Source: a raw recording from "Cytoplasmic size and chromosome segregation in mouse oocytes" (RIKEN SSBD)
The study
The authors make the cytoplasm of mouse oocytes smaller (halved) or larger (doubled), film them and controls through meiosis I, and ask whether cytoplasmic volume affects the acentrosomal spindle, the chromosomes and entry into anaphase.

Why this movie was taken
It is one of many recordings in that comparison; whether this oocyte is halved, doubled or control was not recorded. Left panel: confocal fluorescence, maximum projection of 11 planes 4 µm apart; green (EGFP) is probably spindle microtubules and magenta (mCherry) probably chromosomes, both inferred, as the archive names no markers. Right panel: transmitted light, middle plane only. 200 frames about 5.03 min apart, 0 to 1000 min; 0.119 µm per pixel, field 53 µm. The stage at the first frame is not recorded. Whole-field jumps are probably the microscope re-centring on the chromosomes, and other cells can enter the field. Images are smoothed, gamma 0.8, with one fixed contrast per channel, so a weak channel may show mostly background; bleaching is uncorrected. 24 frames are missing and black. It was not chosen for its content and may be uneventful.

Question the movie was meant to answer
How do the spindle and chromosomes behave over time in an oocyte filmed for this comparison of cytoplasmic sizes?

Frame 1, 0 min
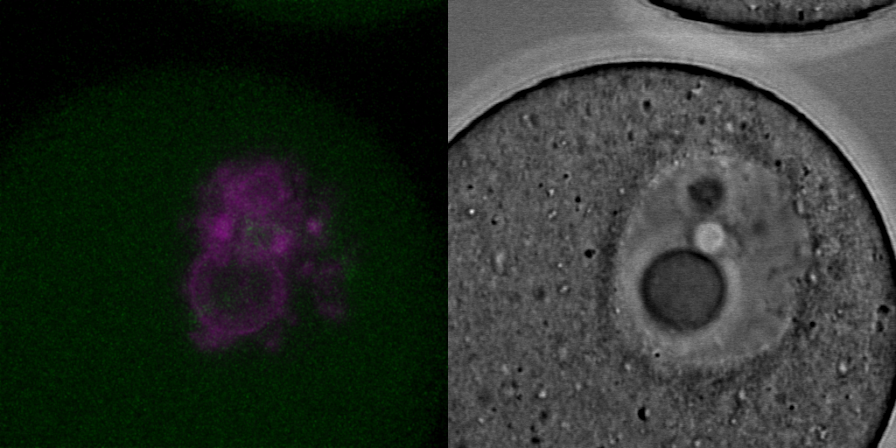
A mouse oocyte is about to be followed through meiosis I, in which paired homologous chromosomes are separated and half are discarded in a small polar body. Normally, rising CDK1 activity dissolves the large nucleus (the germinal vesicle), chromosomes condense, and microtubules assemble around them without centrosomes. This assembly becomes bipolar over hours, the chromosomes align, and the checkpoint restrains APC/C until anaphase. Cytoplasmic volume could matter because it sets the supply of spindle components and may dilute the checkpoint signal.

The oocyte is still in prophase arrest: transmitted light shows an intact, off-centre germinal vesicle about 22 µm wide, containing a large nucleolus and a smaller round body that is probably another. The presumed chromatin marker rims the large nucleolus, with brighter clumps beside it, as in the surrounded-nucleolus state that, in other work, marks fully grown oocytes competent to mature. The chromosomes are therefore not yet individualised. The presumed microtubule reporter is mostly diffuse, with no spindle, but a few faint patches, the largest about 5 µm across, lie over or beside the nucleus. They are probably microtubules at acentriolar organising centres, which in other mouse oocytes sit on the nuclear envelope before it breaks down (PMC4501430). The cell's outline suggests a diameter near 60 µm, smaller than a typical intact oocyte and compatible with halving, but that alone cannot establish it.

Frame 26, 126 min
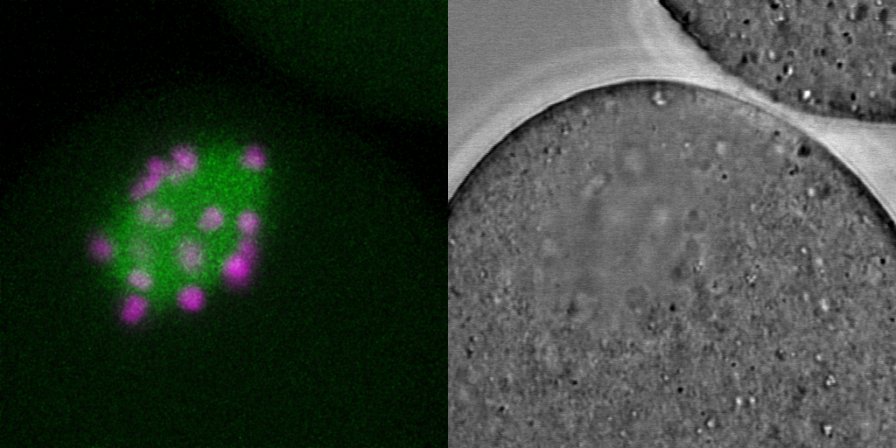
The oocyte has resumed meiosis and is building its acentrosomal spindle. The germinal vesicle broke down between 10 and 15 min: its outline and nucleoli vanished while the chromatin became brighter and clumped, with arm-like extensions. CDK1 activation probably drove both nuclear disassembly and condensation. Microtubules at the nuclear surface, seen as two patches at 10 min, gave way to one main cluster against the chromatin by 20 min, which then spread around it. By 60 min the chromatin had resolved into compact bodies, probably bivalents, embedded among microtubules; overlap in projection prevents a reliable count of the expected 20.

Microtubules then multiplied over the next hour: the reporter's peak brightness hardly changed, but the mass grew from about 17 by 13 to 22 by 15 µm and its total signal rose by roughly 60%. Nucleation near chromosomes, through RanGTP and acentriolar organising centres in other work, is the likely source. Chromosomes meanwhile moved outward, many now lining the mass; those apparently inside may lie on its near or far surface. Microtubule motors probably push them there. The mass is elongated but lacks distinct focused poles or a metaphase plate, so this is prometaphase. Transmitted light shows a granule-poor zone at the same site, suggesting that the assembling spindle excludes larger organelles.

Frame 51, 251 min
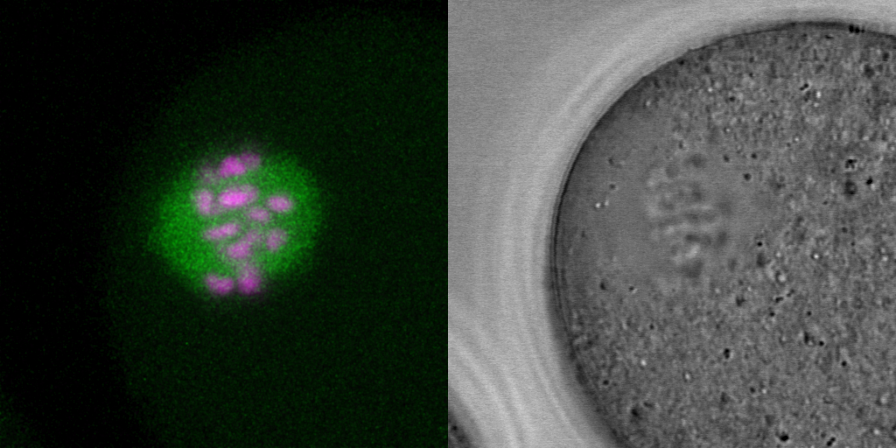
The spindle has become bipolar and the chromosomes are gathering at its equator, so the oocyte is in late prometaphase. By 166 min microtubules extended beyond the chromosomes at both ends, and by 191 min the chromosomes formed a ragged band between two microtubule-rich halves. Outward sliding of antiparallel microtubules, by kinesin-5 in other work, probably drives this polarisation.

The apparent scattering at 211–231 min is probably the spindle seen nearly end-on. Chromosomes then spread across a round profile, many sharp together in the single transmitted-light plane. About 20 bodies can be distinguished at 231 min, supporting their identity as bivalents. Either the spindle turned or the whole oocyte rolled.

Now side-on, the spindle is a broad barrel about 21 µm long. Several bivalents are stretched along its axis, suggesting opposing pulls on homologous kinetochores, but their band remains loose, about 12 µm deep. One pole faces the nearby cortex; since the mass was already off-centre, this does not demonstrate migration. No homologues have separated.

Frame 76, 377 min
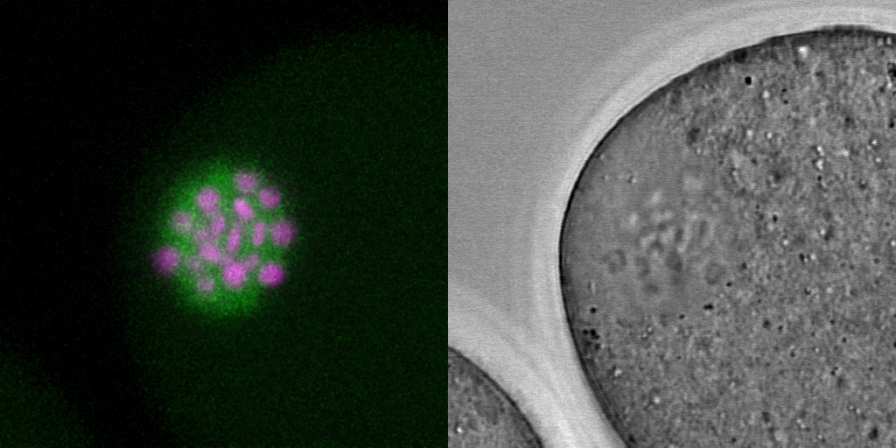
The oocyte has tightened its bivalents toward a metaphase plate, but no homologues have separated, about six hours after germinal vesicle breakdown. Between 251 and 286 min the chromosome band narrowed from about 12 to 7 µm along a spindle still about 20 µm long, so bivalents were congressing without obvious spindle elongation. Strengthening kinetochore attachments and chromokinesin pushing probably contribute.

From about 300 min the spindle swung toward end-on and has largely stayed there. The chromosomes now fill a disc about 16 µm across, matching the plate's earlier side-on length, within a round microtubule profile lacking visible poles. Many outer bivalents look round, as expected if stretched bivalents are seen along their axis; elongated inner ones may be tilted or less well aligned. This favours rotation over chromosome scattering, though alignment cannot now be measured.

The spindle is also closer to the cell surface: its centre lay about 17 µm from the nearest cortex at 286 min and lies about 12 µm away now. This suggests cortical migration, which depends on actin in other mouse oocytes, although rolling of the oocyte could change the projected distance. Seen end-on with the cortex to one side, the spindle probably lies with its flank, not a pole, toward that cortex. The lack of separation fits APC/C still being restrained.

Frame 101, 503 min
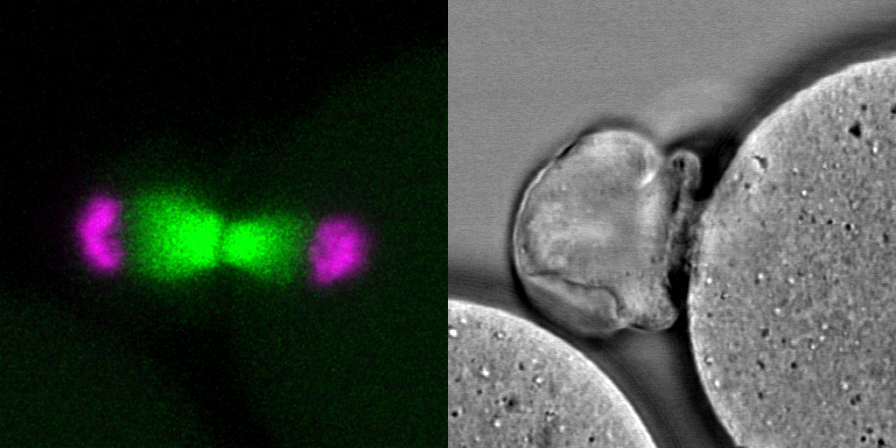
The oocyte has separated its homologues and is extruding its first polar body, showing that APC/C activation finally released separase and lowered CDK1 activity. At 442–472 min the spindle came back into side view, its bivalents still joined, its axis nearly parallel to the adjacent cortex and its centre only about 10 µm beneath it. By 477 min chromosomes were strung out along a spindle lengthened from about 20 to 25 µm, placing anaphase onset at 472–477 min, about 7.7 h after germinal vesicle breakdown.

Anaphase thus began side-on: at 477 min the cortex bulged on both sides of a notch over the spindle's middle. By 482 min two chromosome sets lay about 20 µm apart, the axis had swung by about 40°, and one end lay in a single bulge. Near-perpendicular orientation followed. Similar paired protrusions and rotation are described in meiosis II eggs (PMC3179692), whereas spindle orientation in meiosis I is debated; there, CDK1 loss triggers an actin-driven push of the spindle into the cortex (PMC6168559).

The sets are now compact and about 28 µm apart, with no visible laggards; overlap prevents checking equal shares. Midzone sliding probably adds to this separation. Microtubules have concentrated between the sets and pinched into two bundles, probably compressed by an actomyosin ring. The thin dark gap is probably a protein-dense overlap that excludes the reporter. One set lies in a granule-poor polar body about 18 by 24 µm, the other inside the oocyte. Completed abscission cannot be confirmed.

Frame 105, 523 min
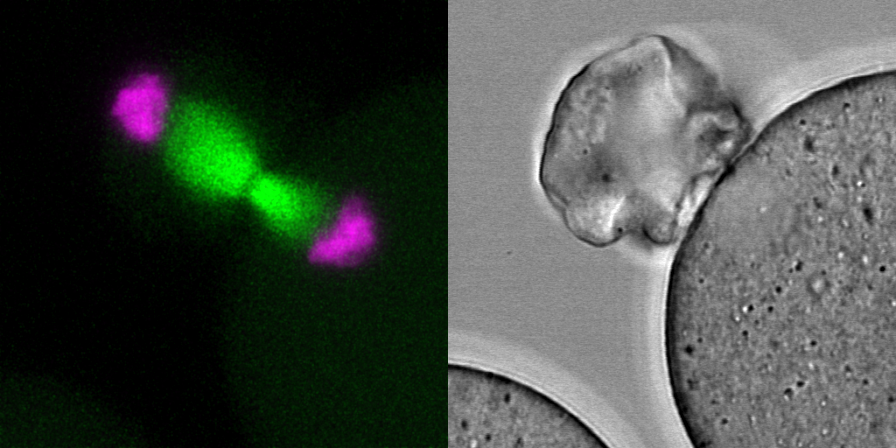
The oocyte is in late telophase I: chromosome separation has stopped while the midzone between the two cells continues to constrict. The sets remain 28–29 µm apart, so spindle elongation was essentially complete soon after 503 min. The waist of the microtubule bundle narrowed from roughly 4.3 to 3.3 µm (width at half brightness), suggesting continued ring closure. The reporter's total signal fell by less than a tenth, so microtubule loss is slight so far; the bundle's core is at the display limit, which hides which side lost more. The bundle still crosses the neck with its dark gap, so abscission is not evident.

Both chromatin masses stay compact and reshape slightly, with no sign of nuclear re-formation. In other work, CDK1 reactivation then carries mouse oocytes directly into meiosis II.

The polar body changes its lobes and folds from frame to frame while the oocyte surface stays smooth, probably reflecting local actomyosin contraction and weak membrane–cortex attachment. The division axis turned about 30° yet stayed nearly perpendicular to the oocyte surface, so the oocyte and polar body probably rolled together.

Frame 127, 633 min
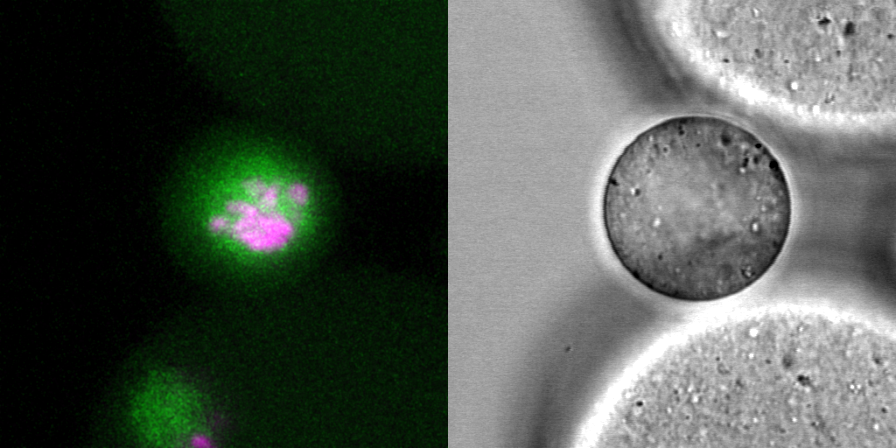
The oocyte has gone directly into meiosis II, rebuilding a spindle around its retained chromosomes without forming a nucleus, as expected if CDK1 activity rose again. The midzone bundle thinned to a faint thread by 558 min, while the polar body smoothed its folds by about 548 min and rounded up, suggesting relaxed cortical contraction. The retained chromatin loosened at 553–558 min into separate bodies, probably paired sister chromatids, spread by 563 min over microtubules near the cortex. At 573–578 min this new mass was elongated, about 18 by 9 µm, with chromosomes along its whole length and no equatorial band. From 588 to 628 min it looked rounder, about 13 µm across, with chromosomes still scattered, as in prometaphase II or a spindle seen end-on. It is now largely out of view.

The polar body behaved differently: its chromatin stayed one compact mass, with no sign of individual chromosomes, until it drifted out of focus and was lost after about 593 min. Its dimming then is a focus effect. No microtubule bridge is visible after 558 min, but abscission cannot be confirmed.

The cell now centred, about 22 µm wide, is a newcomer. It entered beside the upper large cell at 563 min, while the polar body was still in view, so it is probably another oocyte's polar body or a small cell fragment. It already held condensed, separate chromosomes, which gathered into a rough band at 598–613 min and now look clumped. Its chromatin signal is nearly twice that of the oocyte's retained set, though marker levels may differ between cells. Its reporter stays diffuse, without clear poles.

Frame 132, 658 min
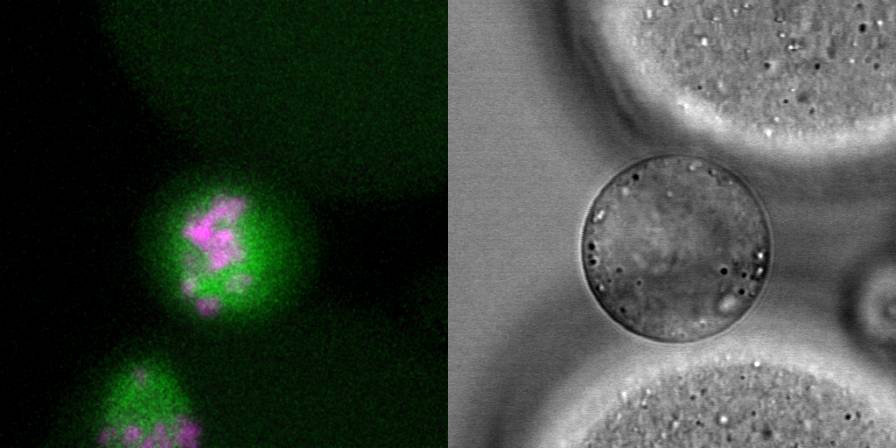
The small neighbouring cell still holds condensed, separate chromosomes without a stable arrangement, so it remains M-phase-like, with no nucleus and no separation into two sets. Its chromatin looks like a clump, a short bar, a scattered patch about 11 µm wide and now a crooked chain about 15 µm long, with outliers. The granules change position just as abruptly in transmitted light, so much of this is probably the cell tumbling, though chromosome movement may add to it. This weakens the earlier hint of a gathering band. The reporter is enriched around the chromosomes without poles, suggesting disorganised microtubules or mostly free tubulin. A small cytoplasm or missing spindle factors could explain that.

At the edge of the large oocyte, the meiosis II spindle has come further into view, with several chromosomes in a row along one side of a microtubule mass about 10 µm across that is otherwise nearly free of them. This looks like one end of a forming bipolar spindle with chromosomes near its equator, but the rest is out of view, so alignment cannot be judged.

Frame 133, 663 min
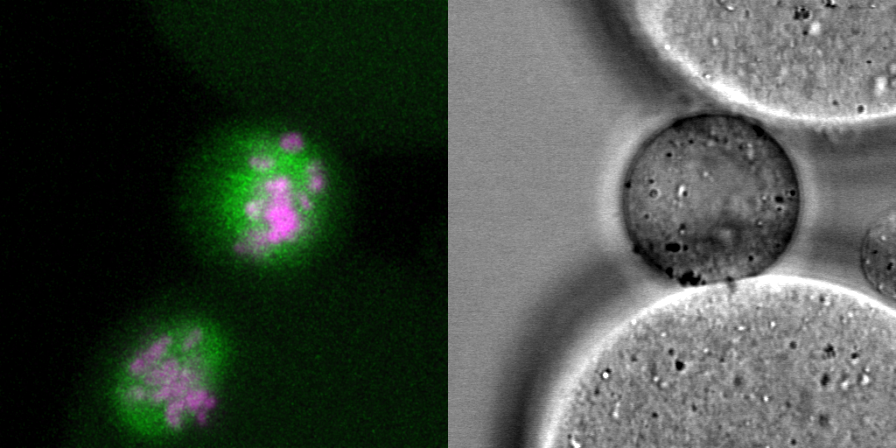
The large oocyte's meiosis II spindle is now almost wholly in view and looks like a short, tilted barrel, about 16 by 10 µm. Microtubule-rich areas with few chromosomes lie at opposite ends, and between them the chromosomes, several of them rod-like, form a loose group about 11 µm across. This fits the previous view of one spindle end with chromosomes beside it, so the spindle is probably already bipolar in prometaphase II. The chromosomes form neither a tight plate nor two separated sets, so sister chromatids are probably still paired. The spindle lies just inside the cell's edge, where a second polar body would eventually form if the egg were activated.

The small cell's chromosomes have nearly reversed their layout, with the main clump now opposite its former side and the outliers across from it. Its granules have also rearranged, partly through a focus shift, so tumbling best explains this. Faint streaks in the reporter hint at microtubule filaments around the chromosomes, but still without poles.

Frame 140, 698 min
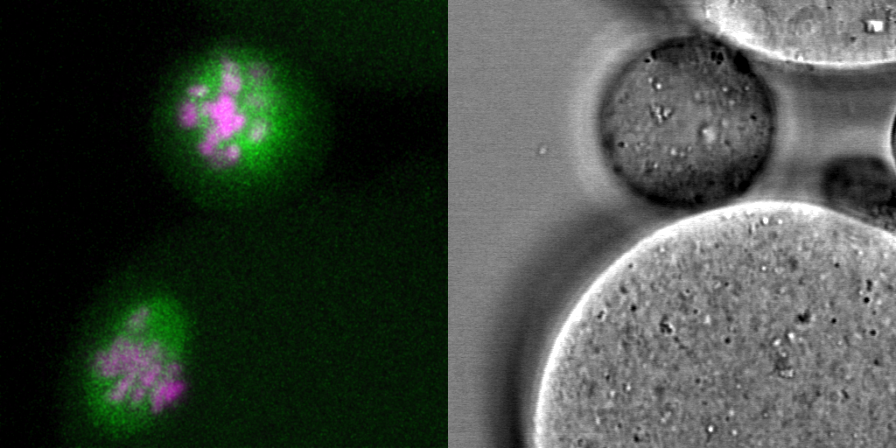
The large cell's meiosis II spindle shows its bipolar form more clearly, with chromosomes gathering between two microtubule-rich ends, so it is probably in late prometaphase II. From 668 min it appears as a barrel about 17–18 µm long in most frames, with a loose chromosome band roughly 7 µm deep and at least one outlier. It looked rounder and more scattered at 693 min, so spindle or cell turning probably changed the view. The barrel lies roughly parallel to the nearby cortex, as meiosis II spindles usually do in mouse eggs. Sister separation is not visible.

The small cell's chromosomes formed a bar about 14 by 6 µm at 688 min, flanked by microtubule reporter, then a rosette about 12 µm across now. Its granules rearranged too, so a tumbling cell may be showing a rough chromosome sheet edge-on and then face-on. Chromosome movement may contribute, and focused poles are still missing.

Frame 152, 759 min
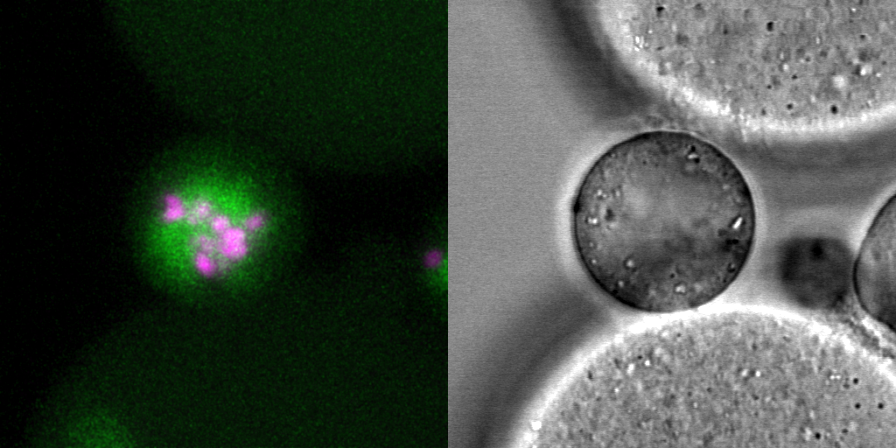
The large cell is holding its meiosis II chromosomes together in a bipolar spindle, with no sister separation up to 749 min. Around 719–729 min, rod-like chromosomes lay along the spindle axis in a band still about 7 µm deep, with microtubules extending to both sides, suggesting that sister kinetochores are being pulled toward opposite poles. The rounder, scattered view at 749 min probably reflects tilting, so tightening into a metaphase II plate is not shown. In other mouse eggs, Emi2 restrains APC/C at that stage until fertilisation. The spindle has now almost left the field.

The small cell remains M-phase-like and about 21 µm wide. Its chromosomes went from a chain about 14 µm long at 729 min to uneven clumps, and are now scattered over about 12 µm. They never formed a clean plate, so the rough-sheet idea gains little support; tumbling and real chromosome movement both remain possible. A granule-poor interior coincides with enriched microtubule reporter, suggesting some organelle exclusion, but without focused poles. A neighbouring cell just entering view also carries compact chromatin.

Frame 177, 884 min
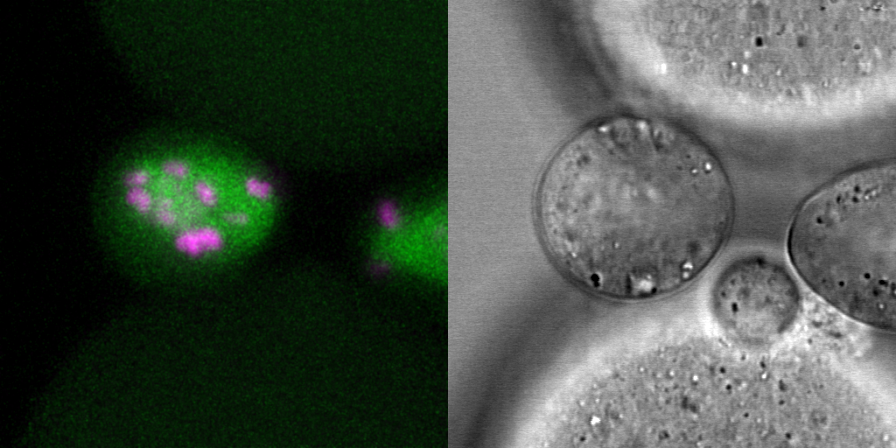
The small cell stays in M-phase with condensed chromosomes that it cannot hold in a plate, but its microtubules have become spindle-like. Up to 759 min the reporter filled a rounded mass, about 13 by 12 µm. By 769 min the mass was about 19 by 11 µm, and it stayed 18–21 µm long until 834 min while its axis swung around. It had looked round through hours of earlier tumbling, so this probably reflects real bipolar elongation, perhaps by antiparallel sliding, and not just a new viewing angle.

From 804 to 829 min many chromosomes clustered across the middle, clearest as a bar at 824 min, with further groups near both ends. This resembles a crude bipolar spindle with unaligned chromosomes. The end groups could instead hint at separation, but no cleavage furrow followed.

The chromosome spread was about 19 µm at 779–824 min, fell to about 15 µm at 844–864 min as the microtubule mass also shortened in view, and is now about 17 µm. With repeated granule rearrangement, this favours an elongated spindle tumbling toward and away from end-on, though poor congression probably adds real movement.

The neighbouring small cell also has compact chromatin beside strong reporter: a few chromosomes lie near its tip and, at 819 min, another group deeper inside. The roughly 10-µm body between the two cells shows neither signal, so it is probably a cytoplasmic fragment. The large cell's spindle is out of view, leaving its meiosis II progress unknown.

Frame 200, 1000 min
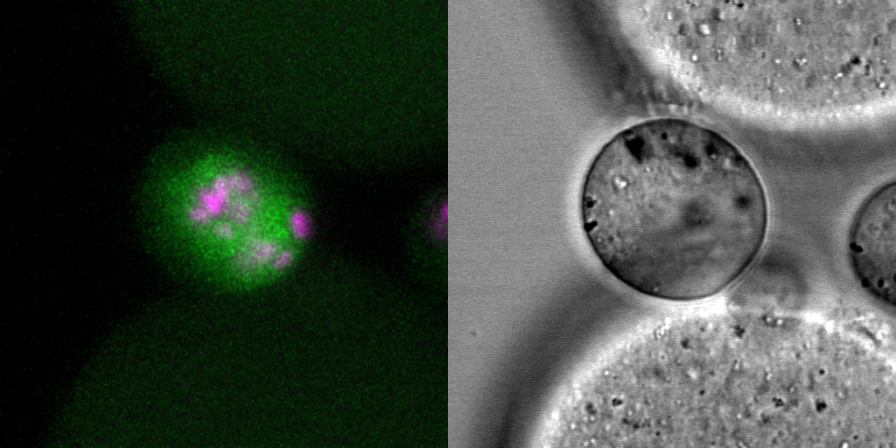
The small cell remains in M-phase to the end, with condensed chromosomes and no stable plate, nucleus or division. At 905 min most chromosomes form a ragged band about 10 µm long, with reporter and outliers on both sides. By 925 min a similar layout lies roughly at right angles, consistent with a crude bipolar spindle tumbling with its cell. From 930 min its microtubule mass mostly looks elongated again, about 16–19 µm long, while chromosomes spread over 17–19 µm at 945–960 min and about 14 µm now. Gathering at the equator never lasts, probably because kinetochore attachments are poor.

The neighbouring small cell is elongated with a distinct waist from about 930 to 955 min. Reporter runs through the waist, with a few chromosomes near the tip of one lobe and a rosette at the constriction. A few chromosomes already lay near that tip in the 800s, before the waist was seen, so they look more like unaligned chromosomes near a spindle end than a newly separated set. The waist may be an abortive, unequal division or simply deformation; the cell later slides almost out of view, so the outcome is unknown.

The large cells' spindles stay out of view, leaving continued metaphase II arrest untested.

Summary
A mouse oocyte completed meiosis I, discarding homologues in a polar body, then entered meiosis II without re-forming a nucleus. It began in prophase arrest with faint microtubule patches at its nucleus; its germinal vesicle broke down at 10–15 min, probably through CDK1 activation. Microtubules, inferred from the reporter, accumulated around condensed bivalents by 126 min and formed a bipolar spindle by 166–191 min. The chromosome band narrowed from about 12 to 7 µm by 286 min. A largely end-on view then hid alignment, while the spindle centre came from about 17 to 10 µm from the nearest cortex by 467 min. Homologues began separating at 472–477 min, as expected when APC/C releases separase. The spindle first lay parallel to the cortex under two bulges, then turned to push one set into the forming polar body; the sets were about 28 µm apart by 503 min. The midzone thinned to a thread by 558 min. From 563 min a new microtubule mass carried the retained chromosomes, probably bipolar by 658–663 min, with no sister separation up to 749 min. The polar body's chromatin stayed compact until it left focus near 593 min. A different, 22-µm cell, which entered at 563 min, then held the centre of the view; its condensed chromosomes stayed unstably arranged until 1000 min.

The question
The movie answers this partly. It shows spindle assembly, bipolarisation, congression and anaphase I in one oocyte (0, 126, 191, 251–286, 472–503 min), with anaphase starting about 7.7 h after germinal vesicle breakdown and no visible laggards once the sets are compact. Plate quality before anaphase is unclear because the spindle was seen end-on or tilted (about 300–467 min); overlap prevents checking equal shares. Without the treatment or matched oocytes, it says nothing about whether cytoplasmic volume changed timing, spindle size or checkpoint strength. The roughly 60-µm diameter only suggests halving. The retained chromosomes can be followed to about 750 min; later frames mostly show another cell and say little about this oocyte.

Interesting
1. Anaphase I began with the spindle parallel to the cortex and two bulges over it, and the axis turned within about 5 min of being seen this way (477–482 min). This resembles meiosis II. One bulge may win by capturing a pole. The sequence is clear, the mechanism a guess, and rolling may add to the turn. Imaging actin and myosin with the spindle in three dimensions every minute would test it.

2. The small neighbouring cell stays M-phase-like for over seven hours (563–1000 min). Its microtubule mass lengthened from about 13 to 19 µm between 759 and 769 min without a lasting plate. It may keep CDK1 activity but lack what stable alignment needs. I am confident of the condensed chromosomes, less of the cause; its origin is unknown. Wide-field tracking, a CDK1-activity sensor and kinetochore labelling would help.

3. The new polar body folds and changes lobes at 503–523 min while the oocyte stays smooth, then smooths by about 548 min. Its cortex may contract differently or grip its membrane weakly. The folding is clear; the cause is a guess. Imaging actin, myosin and phosphorylated ERM, with mild myosin inhibition, would help.

4. A granule-poor zone surrounds the meiosis I spindle, and the forming polar body is also granule-poor (377, 503 min). The spindle may exclude organelles, so that division favours keeping them in the egg. I am moderately sure of the pattern, less of the mechanism. Three-dimensional imaging of organelles, with acute microtubule depolymerisation before anaphase, would test this.

